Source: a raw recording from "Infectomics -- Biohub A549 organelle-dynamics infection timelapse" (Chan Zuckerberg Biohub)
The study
Live A549 human lung adenocarcinoma cells carrying fluorescent reporters are filmed over time on a combined label-free and light-sheet microscope, to record organelle dynamics with and without flavivirus infection. With this marker, 30 fields were infected with Zika virus and 6 were uninfected controls.

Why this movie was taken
It is one field of that collection, not chosen for what it shows, with Zika virus at MOI 5. Left panel: fluorescence, green = TOMM20 (mitochondria), magenta = pAL17 (viral infection reporter). From general knowledge, not the record, such sensors are anchored in the endoplasmic reticulum and move into the nucleus once cut by the viral protease. Right panel: label-free phase of the same field, one plane. There are 61 frames, 30 min apart, from 5 h to 35 h after infection (taking the archive's 'hours post perturbation' as the first frame); 0.227 µm per pixel. Fluorescence is a projection that may not span the full cell depth, shown at gamma 0.7 with fixed contrast; the brightest parts can saturate. Bleaching, drift and focus are not corrected.

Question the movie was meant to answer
Do the reporter's location, the mitochondria and cell shape change during Zika infection, and if so when and in which cells?

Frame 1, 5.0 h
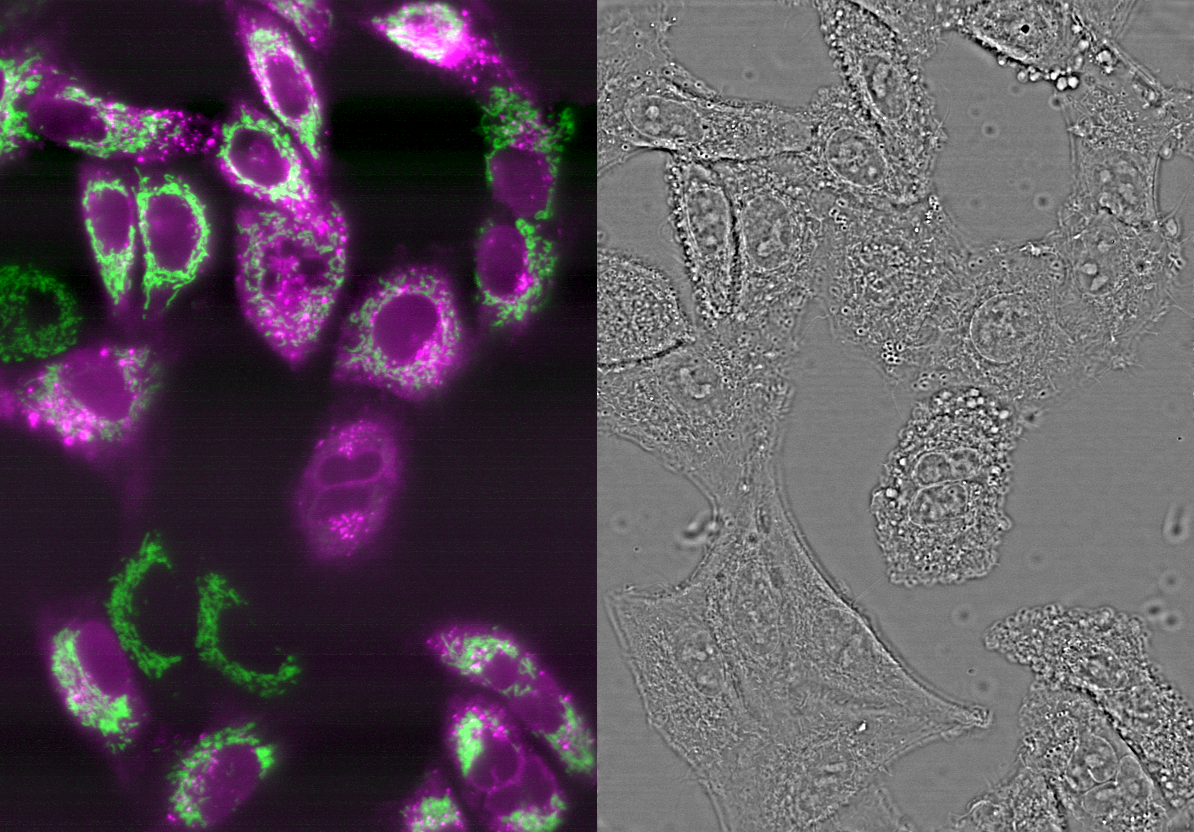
These are A549 lung epithelial cells early in exposure to Zika virus. Their mitochondria are outlined by TOMM20, an import receptor of the outer membrane. Zika is known from other work to translate its RNA at the endoplasmic reticulum (ER) as one polyprotein, which the viral NS2B-NS3 protease helps cut, and to remodel ER membranes into replication sites. If pAL17 works like similar sensors, protease activity would release it from the ER into the nucleus, so the movie can test whether that shift precedes changes in mitochondria and cell shape.

At 5 h most cells look intact: they are spread and attached, with clear nuclei and nucleoli in phase. Mitochondria form threads and short tubules around the nucleus, longest in a neighbouring pair at upper left and shorter in several others. Expression is uneven: a few cells show TOMM20 with little pAL17, while one compact, granular body with two apposed nuclei shows pAL17 with almost no TOMM20. It looks binucleate, but a pAL17 line runs between the nuclei, so two tightly packed cells are also possible.

There pAL17 traces the nuclear envelopes, as an ER-anchored protein should, and many cells also hold bright cytoplasmic puncta. Diffuse nuclear pAL17 is already present in many cells. Uninfected fields of the same experiment carry a similar amount at this time, so it is baseline, probably uncut reporter above and below the nucleus or leaky release. Infection therefore has to be judged by each cell's change from here.

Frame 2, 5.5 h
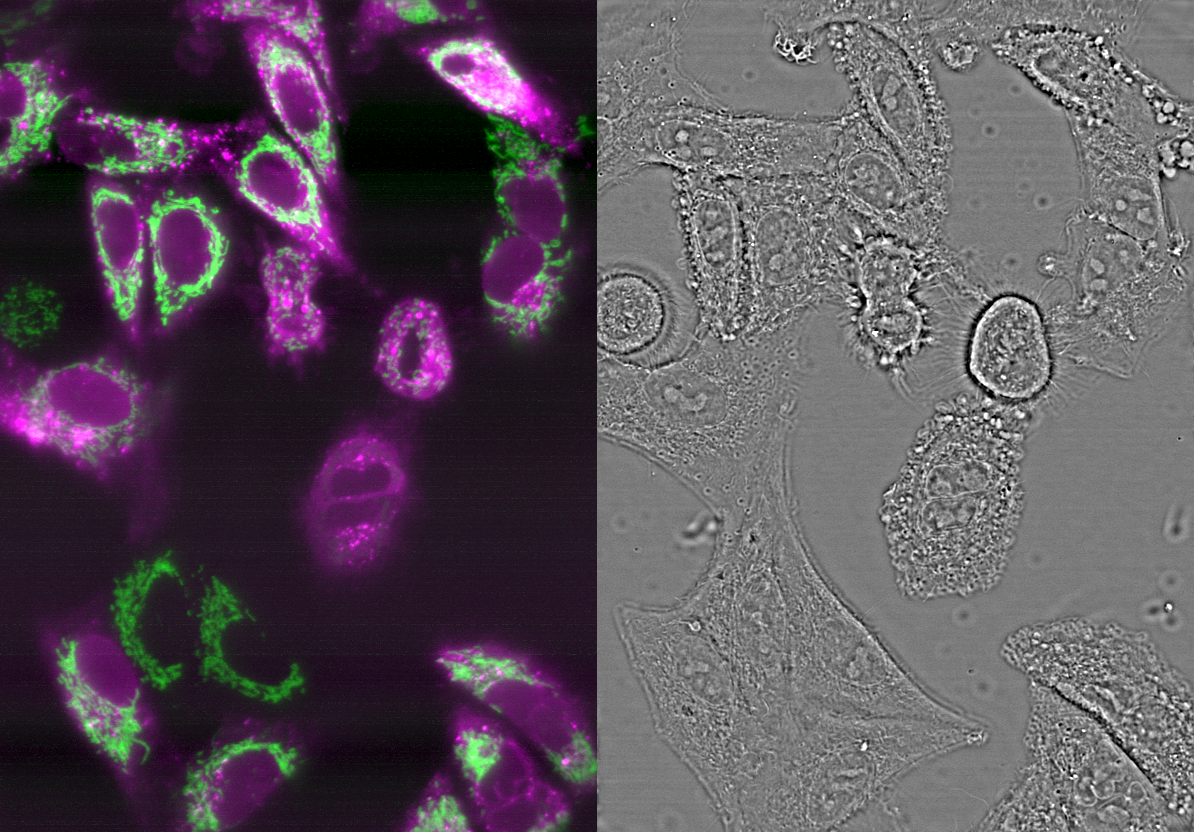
Several A549 cells are going through or entering division, so the largest shape changes here probably reflect the cell cycle rather than viral damage. The spread, mottled cell near the centre has contracted into two blebbing lobes joined by a narrow waist, as in cytokinesis. It already lacked a clear nucleus at 5.0 h, so it had probably entered mitosis by then.

Its neighbour had an intact nucleus filled with pAL17. It has now rounded up, held by retraction fibres, around a bar-shaped central zone that excludes the reporter, probably condensed chromosomes. Loss of its nuclear pool fits nuclear envelope breakdown. Its mitochondria went from threads to short pieces, as mitotic fission does in other cells. The TOMM20-only cell at the left edge has also rounded, probably for mitosis.

The other cells show no clear gain of nuclear pAL17 and keep their mitochondrial threads. Mitosis can thus mimic infection readouts: daughter nuclei may later refill with reporter without any protease activity.

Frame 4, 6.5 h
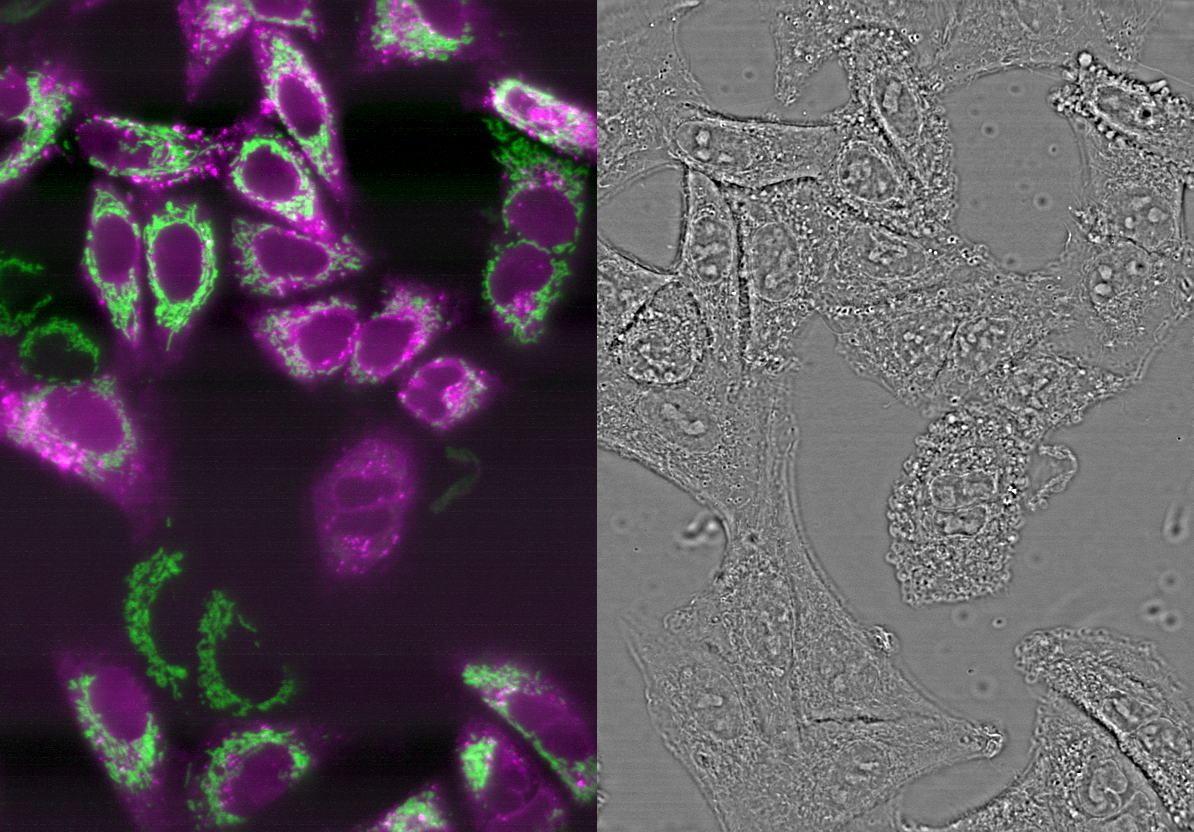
Mitosis finishes in three cells, and the daughters rebuild interphase organisation within about an hour. The two-lobed cell and its rounded neighbour each yield two daughters by 6.0 h, which flatten by 6.5 h, with nucleoli returning in phase. The touching pair are therefore cousins at most, not sisters. The TOMM20-only cell at the left edge also splits, and one daughter is still rounded.

Daughter nuclei refill with diffuse pAL17 by 6.0 h, as re-formed envelopes resume import. The level resembles undivided neighbours, so this needs no new protease cleavage. It also suggests that part of the baseline is a soluble nuclear pool, not just ER above and below. One daughter of the rounded cell has an indented nucleus with pAL17 and mitochondria crowded in the notch, perhaps imperfect nuclear reassembly.

Mitochondrial pieces lengthen into short tubules, probably through fusion. Undivided cells, including the binucleate one, show no clear reporter shift, so infection is not yet evident.

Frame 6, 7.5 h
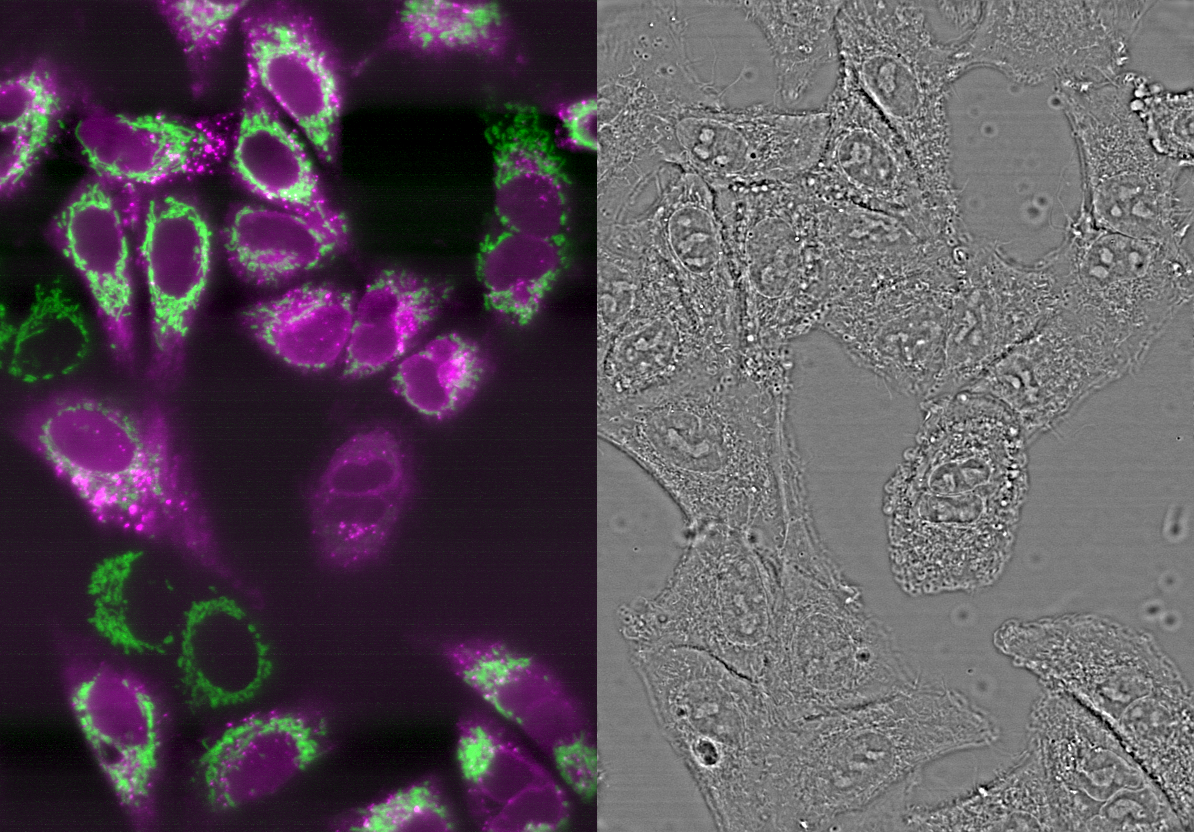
The newly divided cells continue to settle into interphase, and still no cell shows the nuclear rise in pAL17 expected of protease cleavage. The left-edge daughter that was rounded has flattened, with clear nucleoli, and its mitochondria spread as threads around and over the nucleus. In the two cousins, tubules also cross the nucleus and lengthen, which fits continued fusion after mitosis. One cousin's nucleus now looks cleft, and the indented nucleus keeps its pAL17-filled notch, so these shapes probably come from nuclear reassembly rather than infection.

The binucleate-looking body still shows pAL17 along its envelopes with darker nuclear interiors, so its reporter appears mostly uncut. In the large cell at left, pAL17 puncta have shifted from one side of the nucleus to below it, probably as the cell repolarised.

In the cell toward the lower left, a round body excluding both markers appears beside the nucleus at 7.0 h and enlarges by 7.5 h. Its interior is optically thinner than the cytoplasm in phase, so a fluid-filled vacuole is more likely than engulfed debris. Zika can cause vacuolation, but one such body is not evidence of it.

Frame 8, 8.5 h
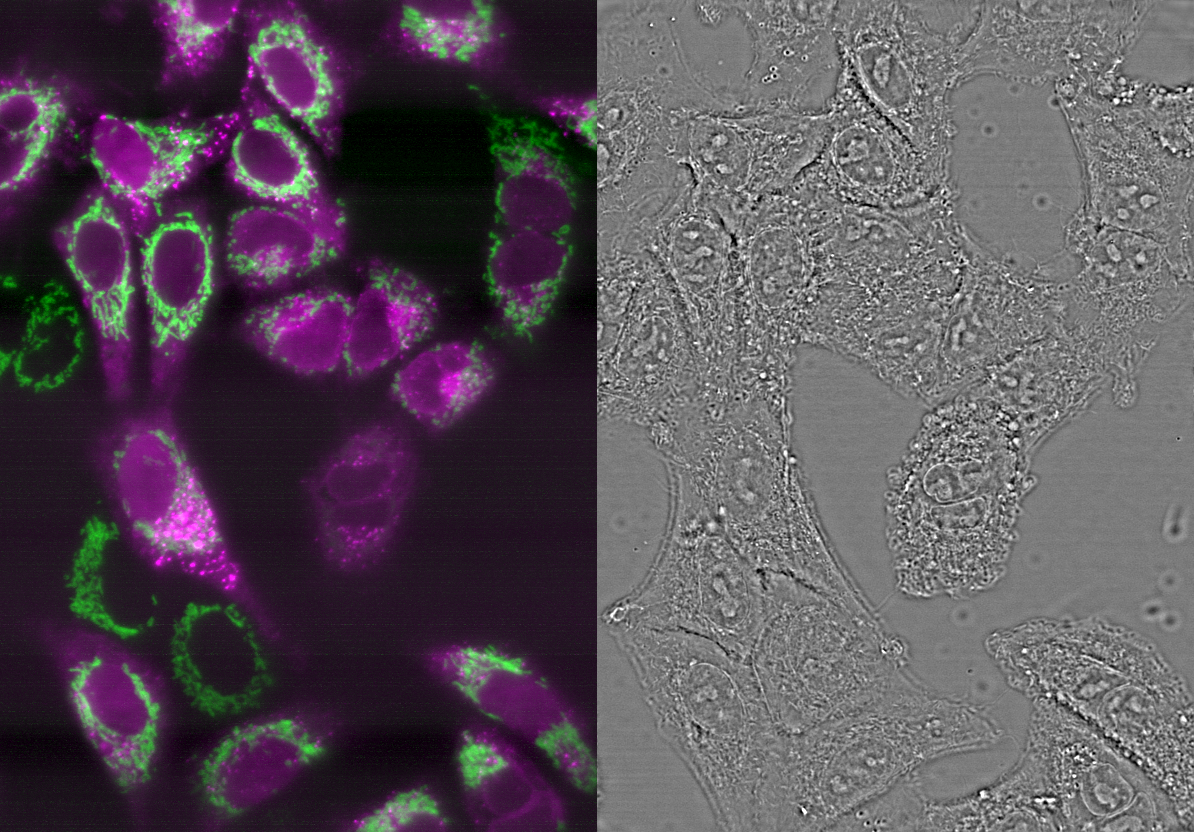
The large cell at left now migrates, which supports the earlier reading that it was repolarising. By 8.0 h it pulls in its left margin, leaving retraction fibres, and by 8.5 h it lies along the edge of the cell-free gap. Its nucleus moves with it, and its pAL17 puncta gather between the nucleus and the tapering lower-right process. This is probably organelle transport during polarisation. The puncta could be ER-derived aggregates or lysosomes holding reporter, but the marker cannot tell which.

In the lower-left cell, the round body shrinks by 8.0 h, and by 8.5 h the marker-free hole has closed, leaving a small remnant in phase beside a smooth nucleus. A fluid vacuole that empties within an hour fits this better than progressive viral vacuolation, although the remnant could refill.

The upper-left pair send mitochondrial threads into their tails. In the compacting cell above them, nuclear pAL17 is clearly brighter by 8.0–8.5 h than at 7.5 h. Compaction could contribute, but it is the first candidate for cleavage. The binucleate-looking body keeps pAL17 on its envelopes, and no other cell has yet shifted.

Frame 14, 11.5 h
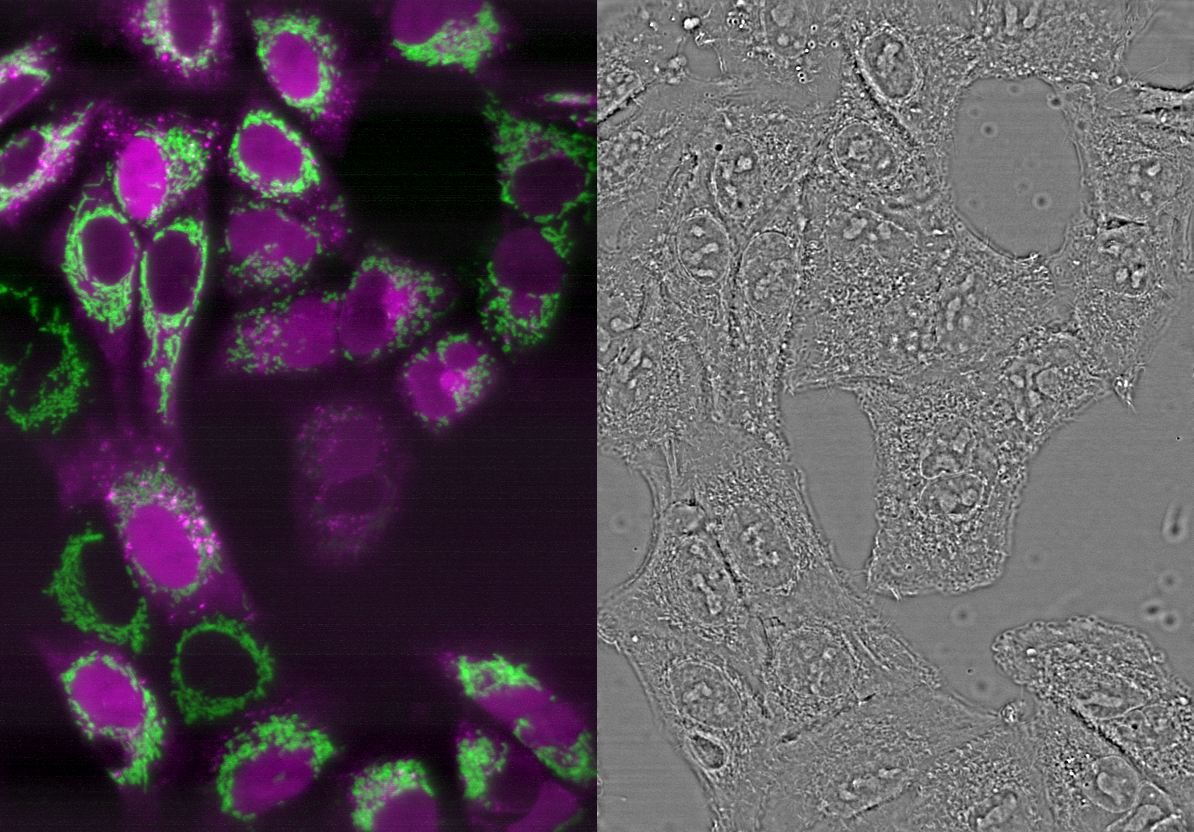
Some cells now show the change expected of viral protease activity: pAL17 rises in their nuclei. It is clearest in the cell above the upper-left pair, where the nuclear signal roughly doubles from 8.5 to 11.5 h. The lower-left cell and the large left cell follow, more strongly by 11 h, and the next cell to the right of the brightest begins at 11.0–11.5 h. The large cell is not rounding, so thickness alone is an unlikely cause there, and none of these divided. Cleavage followed by nuclear import is probable, though higher expression is possible. The pair's nuclei stay dim, so onset is asynchronous. Cytoplasmic puncta also become sparser, but they fade in uninfected fields too, so their loss is not evidence of cleavage.

Mitochondria remain tubular in the brightest cell, so the reporter shift precedes any obvious collapse there. The binucleate-looking body spreads flat with a smoother margin, and from about 10.5 h its upper nucleus fills with pAL17 while the lower keeps a dark interior.

Both daughters of the earlier rounded cell hold dense pAL17 beside or within a nuclear dent, with mitochondria around it. This may be concentrated ER; flaviviruses gather ER in perinuclear replication compartments in other cells (PMC10754076), but these clusters appeared soon after mitosis.

An upper-left edge cell rounds at 11.0 h and has two daughters by 11.5 h. In the lower-left cell the marker-excluding vacuole re-forms at 9.0 h, enlarges and persists.

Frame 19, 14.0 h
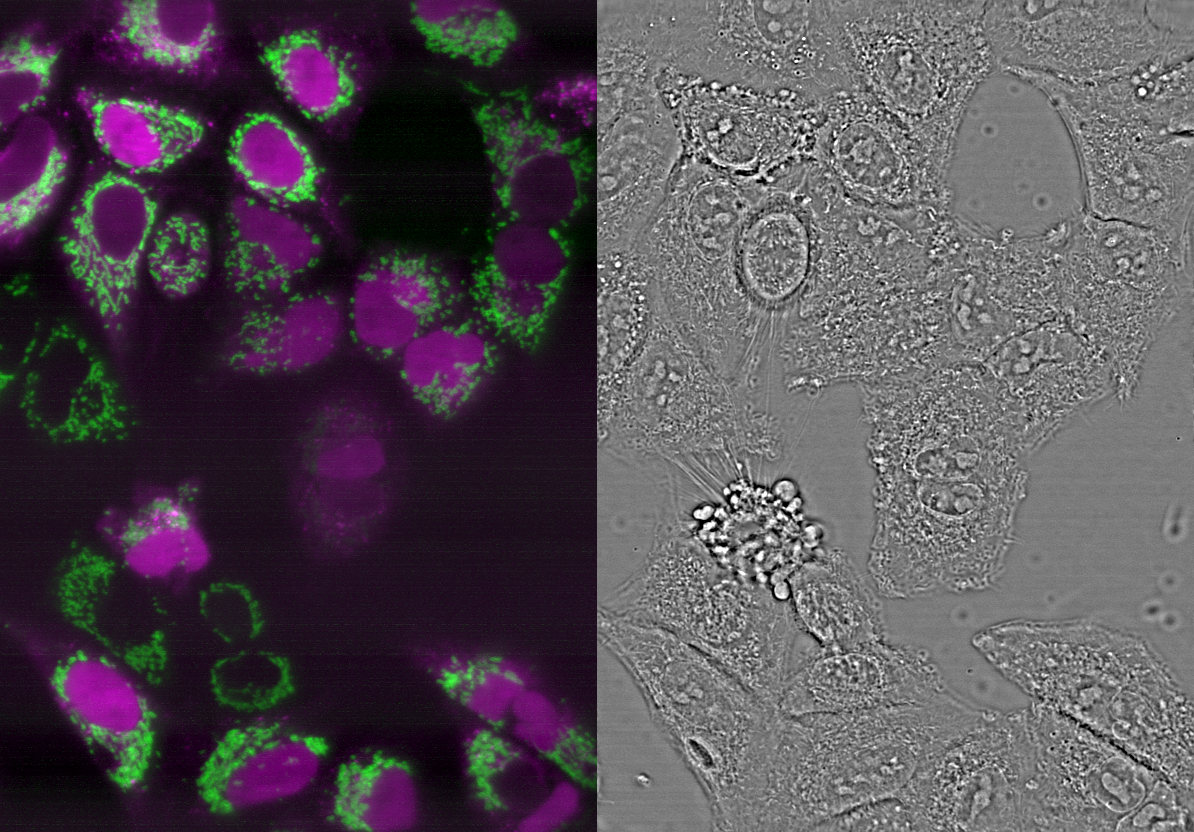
The infected-type response now reaches cell death in one cell, while less affected neighbours still divide. The large left cell, with strong nuclear pAL17 since 11 h, stays spread through 13.5 h. By 14.0 h it has collapsed into a blebbing mass with retraction fibres and clumped mitochondria. Its pAL17 stays concentrated in a compact, nucleus-like body, which argues against mitosis, when that pool disperses. Apoptosis-like death is probable, though its trigger is not shown.

The bright-nucleus cell above the pair pulls in its margins from about 13 h and gains granules or small blebs at its edge, yet keeps mitochondrial threads. Nuclear pAL17 is now also high in two cells to its right. It starts to rise in a daughter of the cell that rounded at 5.5 h, about 8 h after that division, too late for simple post-mitotic refilling.

In the binucleate-looking body the upper nucleus is filled while the lower is still dark. Nuclei sharing one cytoplasm should receive freed reporter together, so this lag hints at two tightly apposed cells.

By contrast, a TOMM20-only cell divides at 13.5 h. The pair's right-hand member rounds by 14.0 h, losing its low nuclear pAL17 pool and breaking its threads into short pieces, as expected for mitosis.

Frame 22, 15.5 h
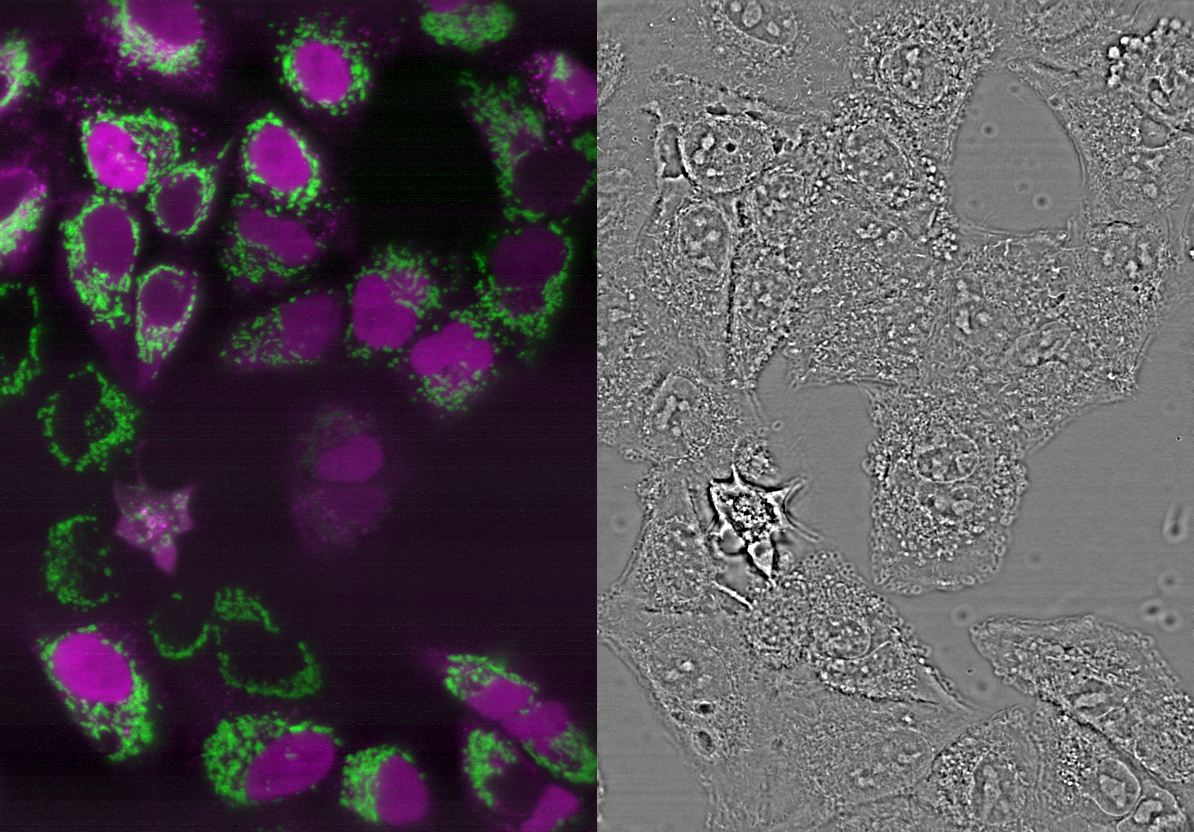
The dying large cell completes its collapse, while two neighbours finish dividing. By 14.5 h its compact pAL17 pool has spread through the blebbing body, by 15.0 h the cell has shrunk, and by 15.5 h it is an angular remnant with fragmented, clumped mitochondria. Loss of the nuclear pool probably reflects nuclear breakdown late in death. It disperses after blebbing starts and without division, which strengthens the death reading over mitosis.

The pair's right-hand member has split by 14.5 h. Its daughters hold only faint nuclear pAL17, so there is no sign of cleavage beyond baseline. Their undivided partner is slightly brighter from 15.0 h. The TOMM20-only cell below the dying one rounds at 14.5 h and separates by 15.0 h, leaving a thin strand, probably the intercellular bridge.

The cell above the pair keeps strong nuclear pAL17 and mitochondrial threads as gaps open at its retracting margins. The bright-nucleus cell to its right gains edge granules, possibly early injury. A pAL17-positive cell at the upper-right edge also blebs. In the binucleate-looking body the upper nucleus is filled while the lower only begins to brighten, so the two still respond hours apart.

